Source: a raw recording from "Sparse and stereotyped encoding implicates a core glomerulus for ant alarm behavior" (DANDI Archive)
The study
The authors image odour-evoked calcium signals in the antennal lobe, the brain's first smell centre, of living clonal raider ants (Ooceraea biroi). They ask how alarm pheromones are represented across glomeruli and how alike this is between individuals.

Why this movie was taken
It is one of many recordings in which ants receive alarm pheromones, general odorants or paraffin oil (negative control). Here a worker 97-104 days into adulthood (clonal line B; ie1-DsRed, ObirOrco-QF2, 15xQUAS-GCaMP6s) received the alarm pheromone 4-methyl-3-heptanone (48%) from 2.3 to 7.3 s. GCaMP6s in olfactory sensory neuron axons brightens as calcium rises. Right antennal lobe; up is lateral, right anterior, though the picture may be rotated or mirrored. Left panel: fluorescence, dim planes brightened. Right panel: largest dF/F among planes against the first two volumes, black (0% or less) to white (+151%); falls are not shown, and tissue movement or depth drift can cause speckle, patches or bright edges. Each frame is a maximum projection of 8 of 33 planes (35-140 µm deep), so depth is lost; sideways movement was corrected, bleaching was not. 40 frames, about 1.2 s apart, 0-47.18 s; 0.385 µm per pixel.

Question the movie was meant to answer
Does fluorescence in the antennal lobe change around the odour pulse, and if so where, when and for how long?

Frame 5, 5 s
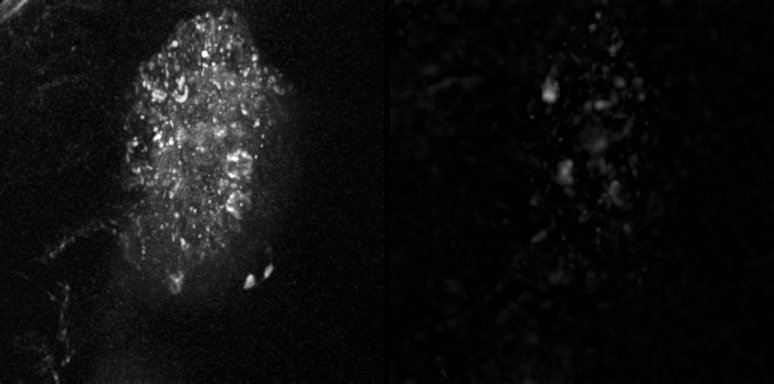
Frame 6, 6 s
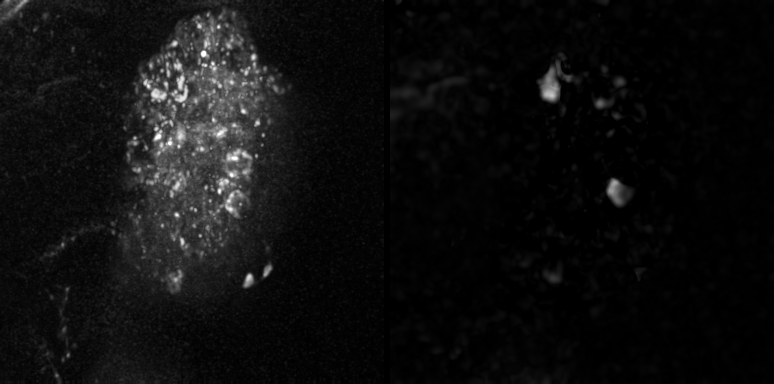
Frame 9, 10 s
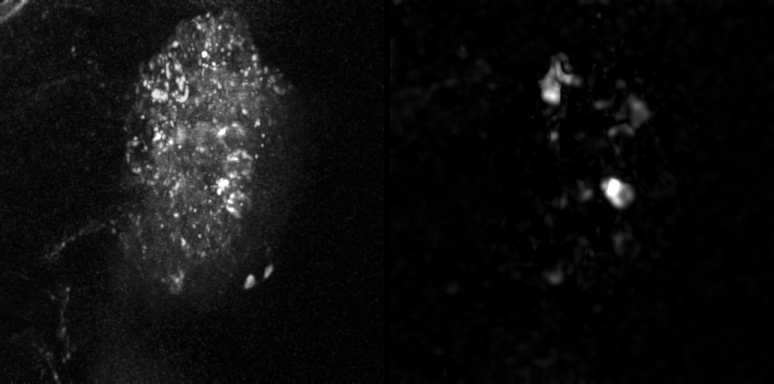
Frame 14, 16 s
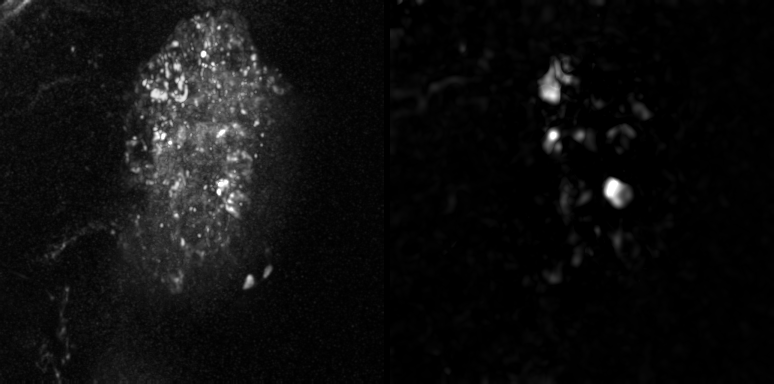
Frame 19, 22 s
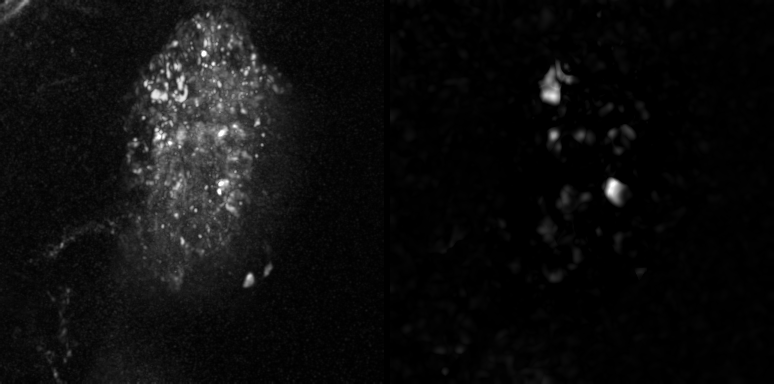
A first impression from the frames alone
The glomerulus that responds first decays last; the one that responds later peaks higher and fades sooner. Seen: the glomerulus beside the crescent brightens clearly at 5 s, when the other shows only a trace. The second then overtakes it and reaches the display ceiling at about 7-15 s. It falls below the first by 28-34 s and is lost in mottling by about 45 s, while the first is still raised at 47 s. Earlier notes report the same order and similar decay in a second trial. Known: a sensitive receptor crosses threshold earlier as odour builds up and later as it clears. Inference: early on and late off in one glomerulus, with late on, early off and higher gain in the other, is what two receptors of different sensitivity reading one slowly clearing odour would give. Different calcium clearance alone would explain the offsets but not the onset order. If so, the ratio between the two glomeruli could carry concentration or time since release of the alarm signal. The onset difference is only one volume, and plane timing could contribute.

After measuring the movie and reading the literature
Early-lit pheromone glomerulus outlasts another, one ant
In 2 of 2 trials in one ant, but in neither of two other ants, the smell-processing unit that an alarm pheromone lit first stayed lit far longer than a second, later one; why is untested.

What is missing comes first. No dilution series, measured odour time course or per-plane timing is available, and the one internal test of the reader's mechanism went against its simple form.

The offset half of the observation is solid in one ant. After 4-methyl-3-heptanone, the lobe-edge glomerulus (A) ends at about 65% of its dF/F peak, whereas the one near the rings (B) is nearly gone by 40 s. Late decay constants are about 88 and 11 s, and in a second trial 78 and 9 s. It survives bleaching correction and every disc size and position tried.

The onset half is visible in both trials: A is more than half risen at 5 s when B is only starting. In dF/F the lag at 20% of peak (0.70-1.03 frames) just exceeds the 0.63 frame that plane timing could supply, but in raw fluorescence it is not robust. 'Peaks higher' is shaped by clipping and disc choice and does not hold in the repeat once bleaching is corrected.

The reader proposed two sensitivities reading one clearing odour. Then A should be the same function of B rising and falling. Uncorrected traces nearly satisfied this at high B; bleaching-corrected ones do not, with A 5-7 SD lower on the rise at frames 5-6 in both trials. Sampling and indicator rise time could contribute. Nor does earlier onset predict longer persistence among other responders: a late site in the main movie also persists, and an early site in the repeat is brief.

I therefore favour a ligand-dependent slow shut-off in A, with or without greater sensitivity. The same site rises to a similar or larger dF/F after 3% 4-methyl-3-hexanol and decays in 23 s, so the tail is not fixed in A. Odour and dose changed together, so this is inference.

The whole pattern holds in 2 of 2 heptanone trials in one ant and in 0 of 2 other ants. In one of those a lobe-edge site leads but does not outlast B; the other has no early lobe-edge response. Paraffin oil in a further ant shows nothing like it.

The source paper could not be opened. The nearest opened paper, from the same group, plots time courses of six alarm-responsive glomeruli and notes one age-related slow decline. Slow, dose-related or odour-specific after-responses are known in bees, flies and moths. What remains is a paired description in one animal. Any role for the ratio in signalling dose or elapsed time is untested.

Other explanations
1. Pure sensitivity difference reading a slowly clearing odour (the reader's account): about 25%. FOR: predicts early on plus late off; the uncorrected loop is nearly closed at high B and the hexanol loop is nearly closed (residuals -0.3 to -2.5 SD). AGAINST: the corrected loop opens by about 5-7 SD at frames 5-6 in both heptanone trials. Onset does not predict persistence across responders: Spearman of half-rise time with end/peak is -0.21 (7 sites), -0.38 (8), +0.80 (4), +0.40 (4), none significant. Main-movie site (135,163) starts late (frame 9.6) and ends at 0.65 of peak; repeat site (232,160) starts early (4.6) and ends at 0.13.
2. Calcium clearance or indicator saturation fixed in A: about 7%. AGAINST: 23 s decay after hexanol.
3. Depth drift or movement making A's tail or B's loss: about 8%. FOR: whole-image correlation falls to 0.92, rings change, mottling after 28 s. AGAINST: the repeat has far less late mottling (0.95) and the same time constants; A's baseline recovers between trials.
4. Plane acquisition time as sole source of the onset order: about 15% for the onset clause; it cannot touch the offset.
5. Display clipping or dF/F baseline: rejected for the offset, since left-panel fluorescence agrees; it does affect the peak comparison.
Lingering odour in the olfactometer is compatible with the best explanation and rival 1. Coding of dose or time since release is untested. (The onset clause is separate, so these figures do not sum to 100.)

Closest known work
Nearest: PMC11265976 (opened in passages). Same species, sensor, odours and laboratory; time series per glomerulus; one glomerulus (PG_b) declined more slowly in old than young ants for 3-hexanone. What is left as new: the paired onset and offset order of two glomeruli within a trial, in one ant.
PMC3474990 (opened). Honeybee antennal lobe: at higher concentrations, broader glomerular curves with slower decay. Differs in species and in comparing doses.
PMC5960692 (opened). Fly receptor-neuron axons: prolonged, odour-specific calcium after offset, pattern changing at offset, with near-rectangular pulses. Same kind of phenomenon; no early-on/late-off pairing in the passages read.
PMC11449909 (opened). Moth and fly receptor neurons: prolonged responses from adsorbed odour or slow receptor inactivation; tonic or phasic shape can be neuron-specific. Not glomerular pairs.
PMC4712294 (opened). Moth projection neurons: duration grows with concentration, but mean latency did not fall with it until undiluted odour.
PMC6397951, PMC3499765: search results only; glomerulus-specific latencies in mouse, receptor-dependent dynamics in fly.

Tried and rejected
Duplicate or spliced frames: none; adjacent differences at least 4.8 grey levels. Display clipping as cause of the offset order: rejected with left-panel traces. Bleaching (12-15%): correction keeps the offset order but weakens the shared-readout test. Noise: random discs as null. Disc placement: offset robust, raw-fluorescence onset and peak order not. A rule that earlier responders end later: no support in 4 movies. Fixed slow clearance in A: disfavoured by hexanol. Not possible: per-plane traces, dilution series, odour at the antenna.
Processing: maximum projection can mix depths and hides plane time (relevant to onset); largest-dF/F-among-planes favours positive noise and adds late mottling (relevant to B's tail and to weak sites); clipping affects peak. None explains a reproducible 0.6-0.9 against at most about 0.3 end level in raw-like fluorescence. No averaging over trials; all 40 volumes, but only 8 of 33 planes, are shown, so part of either glomerulus may lie in unseen planes.

